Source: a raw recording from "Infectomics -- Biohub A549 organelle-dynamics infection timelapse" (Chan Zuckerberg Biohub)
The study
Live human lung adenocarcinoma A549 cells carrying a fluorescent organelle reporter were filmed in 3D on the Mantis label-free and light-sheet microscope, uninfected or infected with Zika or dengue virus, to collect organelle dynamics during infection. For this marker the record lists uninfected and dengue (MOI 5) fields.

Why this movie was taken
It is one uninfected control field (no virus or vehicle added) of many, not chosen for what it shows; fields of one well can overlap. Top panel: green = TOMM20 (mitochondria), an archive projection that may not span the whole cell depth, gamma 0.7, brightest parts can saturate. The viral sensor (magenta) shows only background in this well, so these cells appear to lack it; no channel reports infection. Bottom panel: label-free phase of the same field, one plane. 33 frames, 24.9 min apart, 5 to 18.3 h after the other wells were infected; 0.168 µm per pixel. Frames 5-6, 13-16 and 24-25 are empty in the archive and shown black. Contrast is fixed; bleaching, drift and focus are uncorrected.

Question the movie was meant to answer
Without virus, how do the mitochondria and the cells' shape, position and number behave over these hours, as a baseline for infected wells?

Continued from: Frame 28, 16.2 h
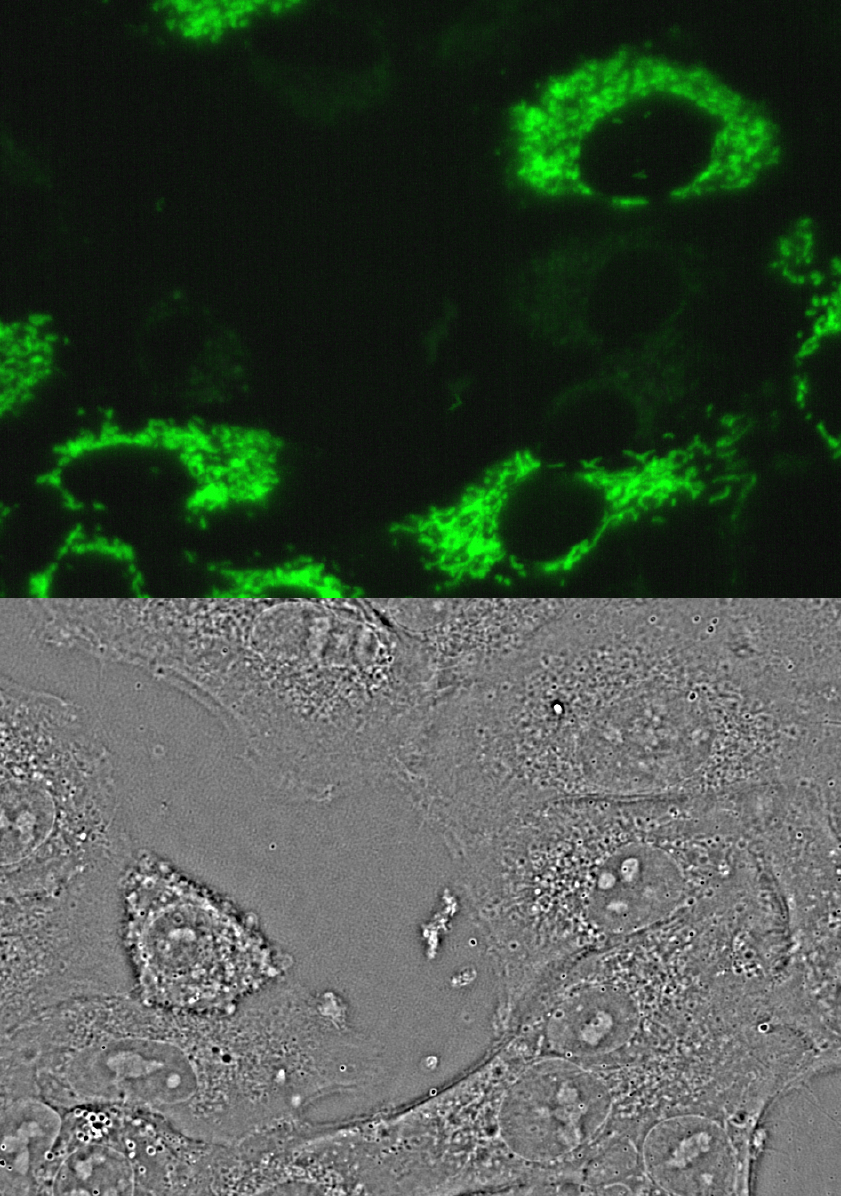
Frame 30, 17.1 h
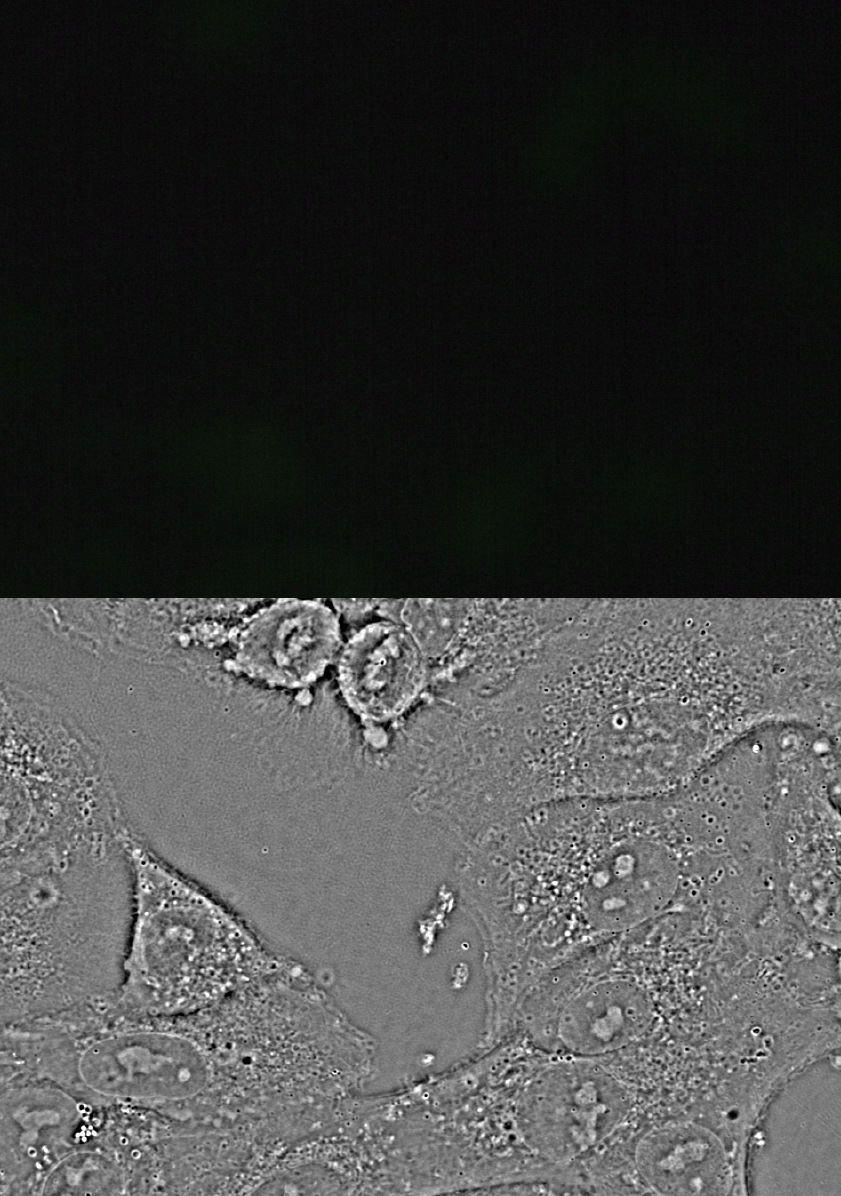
The upper cell has probably just divided. Its nuclear outline is no longer clear at 16.6 h while the cell is still flat, and by 17.1 h two compact, blebbing cells sit side by side in its place, each with a nucleus, with fine retraction fibres left across the former lamella. That makes early chromosome condensation more likely than my earlier folding guess for the banded nucleus. Rounding and cleavage fell between frames, so arrival or contraction of two cells is not excluded. At the right edge, paired compact cells appear at 16.6 h, one with mitochondria ringing its nucleus, and flatten by 17.1 h, perhaps after a second division mostly out of view.

The left compact cell loses its refractile rim and stretches into a triangle with concave, tensed edges, again favouring respreading over death. The flat cell beneath advances to the bay's far side.

TOMM20 vanishes everywhere at 17.1 h while the cells stay intact, so this is a failed acquisition, not mitochondrial loss.

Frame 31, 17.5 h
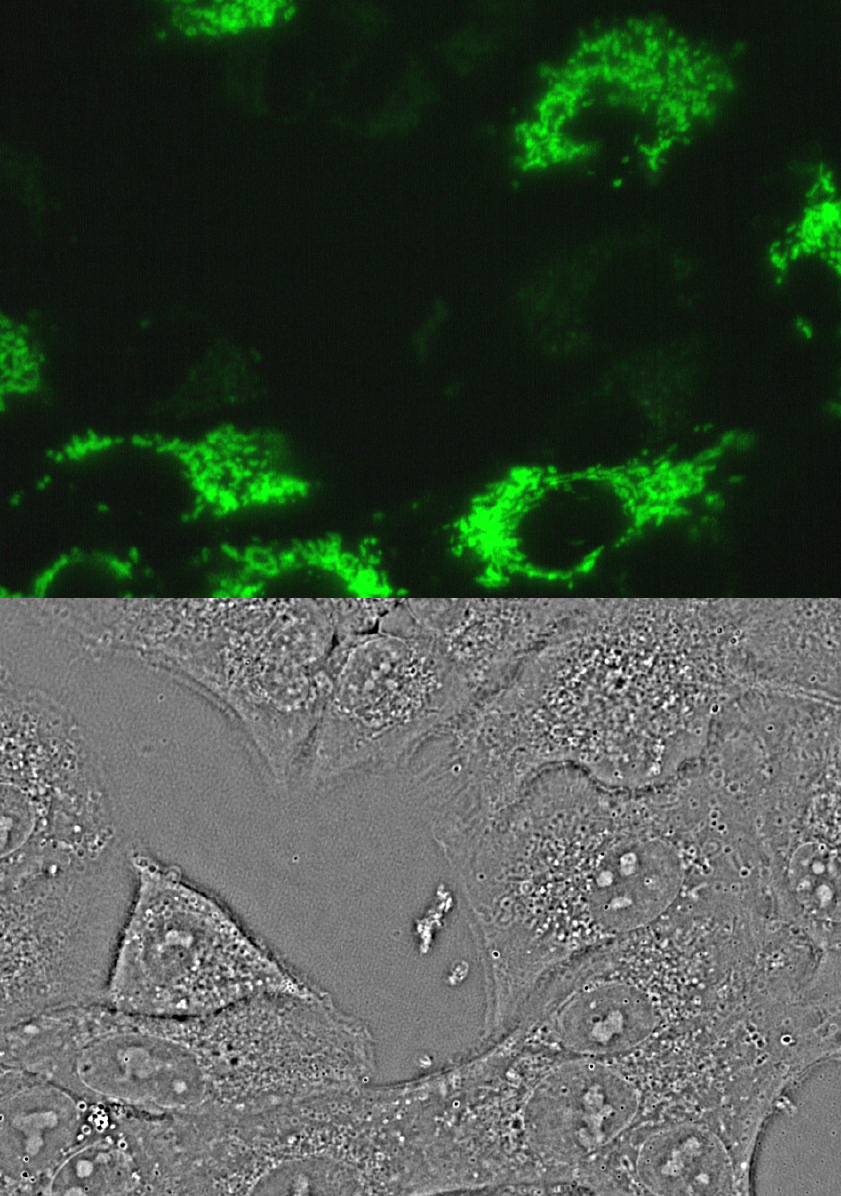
The two compact upper cells are spreading again quickly, as daughters do when they rebuild adhesions in early G1, which strengthens the case for a division just before 17.1 h. Within 25 min they lose their blebs and thick, rounded edges and push thin lamellae back over the area their retraction fibres had marked. Their nuclei now look rounder and flatter, with several small bodies that are probably nucleoli re-forming in place of the earlier coarse, banded texture. Both show only faint TOMM20, compatible with one weakly expressing parent, although cleavage itself was never seen.

TOMM20 returns with organised networks in the other cells, confirming that its loss was technical. The brightest cell is changing: its nuclear outline disappears under a coarse, thicker texture, its lower margin draws in with a scalloped edge, and its mitochondria arch around the nuclear space as short, separate pieces. The upper cell also lost its nuclear outline while still flat at 16.6 h, before the two compact cells appeared, so this cell may be entering mitosis, though a simple contraction could look the same. The lower cell's mitochondria ring its nucleus and extend into the right process. The left compact cell holds its tensed triangle, and the gap persists. At the right edge, a cell flattens further, exposing distinct nucleoli.

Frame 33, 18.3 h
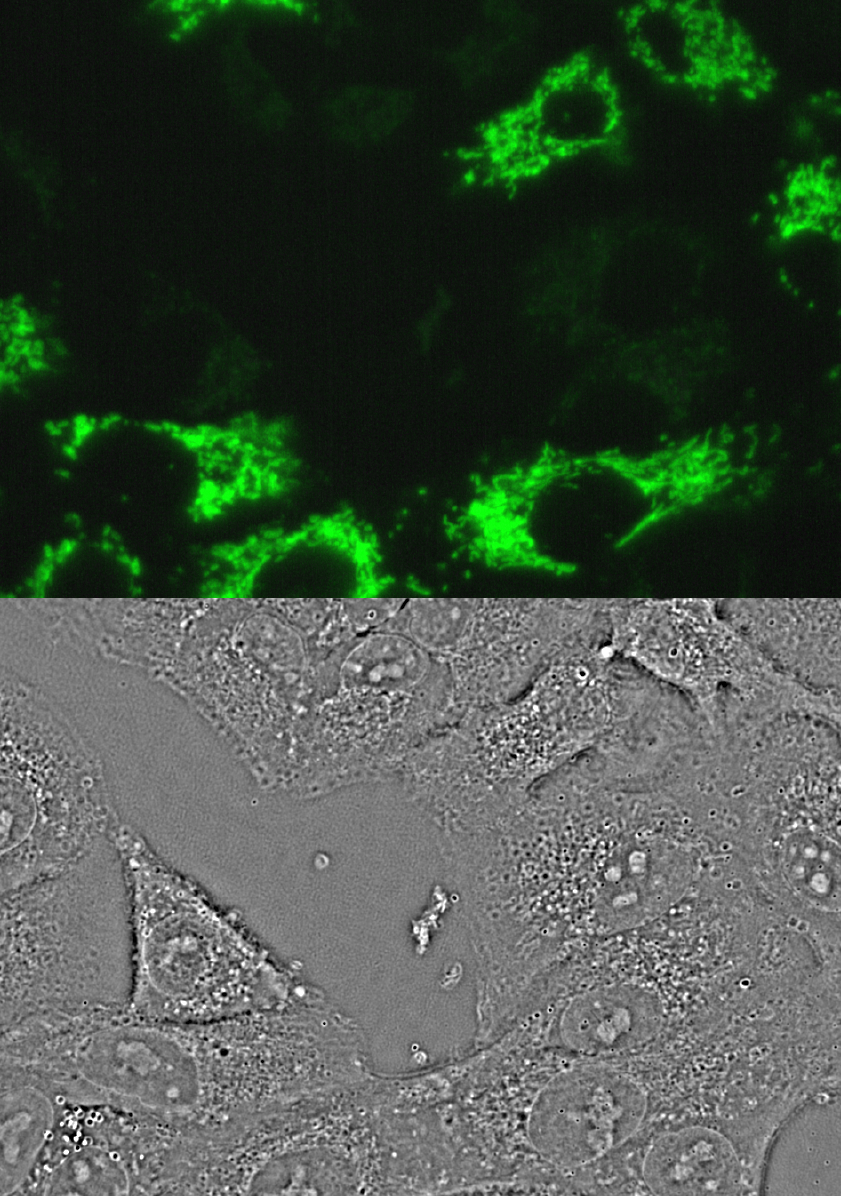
The brightest cell has probably divided. By 17.9 h it has pulled its broad lamella into a thick, compact body held by two long tethers, as cells do when adhesions disassemble and cortical tension rises. Its mitochondria close into a ring of short pieces; in other cells CDK1-activated Drp1 drives mitotic fission, but crowding could look similar. By 18.3 h two similarly bright, smaller networks stand in its place, each curving around a dark nuclear space, and the lower-left cell spreads along the track of one tether. This fits inheritance of mitochondria by both daughters. Cleavage fell between frames, and 25 min is fast, so contraction plus arrival of a second bright cell remains possible.

The earlier putative daughters keep flattening, merging their lamellae into a smoother front. The left compact cell stays triangular with small edge blebs, and the lower cell keeps its network. Even without virus, then, these cells contract, round up and reshape their mitochondria, none of which alone would indicate infection.

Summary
A549 cells spread with actin-rich lamellae, pull on shared edges, probably through actomyosin, and reposition mitochondria, probably along microtubules. At 5.0 h they border a wide open area. From about 6 to 16 h they crawl inward, make contacts and narrow the gap in view from about 4,500 to 2,000 µm², leaving a roughly triangular opening that persists at 18.3 h. Two compact, bleb-rimmed cells flatten. The right one stays spread after 7.5 h, while the left one spreads by 11.7 h, contracts at 13.7 h and is a tensed triangle from 16.6 h.

Divisions are inferred, because cleavage always fell between frames or out of view: a left-edge cell rounds at 7.9 h and a probable daughter spreads by 9.2 h; two compact upper cells appear at 17.1 h and respread by 17.5 h; the brightest cell loses its nuclear outline at 17.5 h, contracts at 17.9 h and two bright cells occupy its place at 18.3 h. A compact right-edge pair at 16.6 h and a cell that rounds between the upper cells at 12.5 h are weaker candidates. TOMM20 networks stay organised around nuclei, shifting between arcs, rings, threads and short pieces. The signal loss at 17.1 h was technical.

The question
Partly. Without virus, mitochondria mostly remain perinuclear, extend into processes as cells elongate (11.7, 13.7 h) and reorganise without lasting collapse. Cells migrate, close ranks and contract reversibly (5.0, 11.7, 13.7, 16.6 h). Cell number in view rises through about three probable divisions, possibly more, plus arrivals such as the bright cell entering from below (16.2 h), and I saw no clear death. Proliferation and death rates cannot be measured from one small field with cells crossing its edges. Fission and fusion cannot be resolved at 25 min, with focus changes (soft network at 11.7 h, sharp at 13.7 h) and missing frames. TOMM20 gives no membrane potential, and this movie alone cannot show how infected cells differ.

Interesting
1. The left compact cell switches repeatedly between blebbed and spread shapes while keeping its nucleus. This could reflect cycles of cortical contractility and adhesion rather than injury. I am moderately confident that the change is reversible, less so of its cause. Imaging actin and a death dye, with ROCK or myosin inhibition, would test it.

2. TOMM20 level differs strongly between neighbours, yet two probable sister pairs match: faint in the upper pair (17.5 h), bright in the other (18.3 h), whose summed signal is close to that of the single cell at 17.5 h. Reporter level may be inherited with the mitochondria. The variation is clear, but inheritance rests on two inferred divisions. Faster filming with lineage tracking, and endogenous TOMM20 staining, would test it.

3. The upper cell's nucleus shows parallel bands at 16.2 h, about 50 min before two compact cells appear, and the brightest cell loses its nuclear outline at 17.5 h, about 50 min before two bright cells do. Phase may therefore reveal mitotic entry without a label. Confidence is low to moderate, since folding, contraction or focus could mimic it. A live DNA dye or phospho-histone H3 staining, with frames every 2–3 min, would decide.

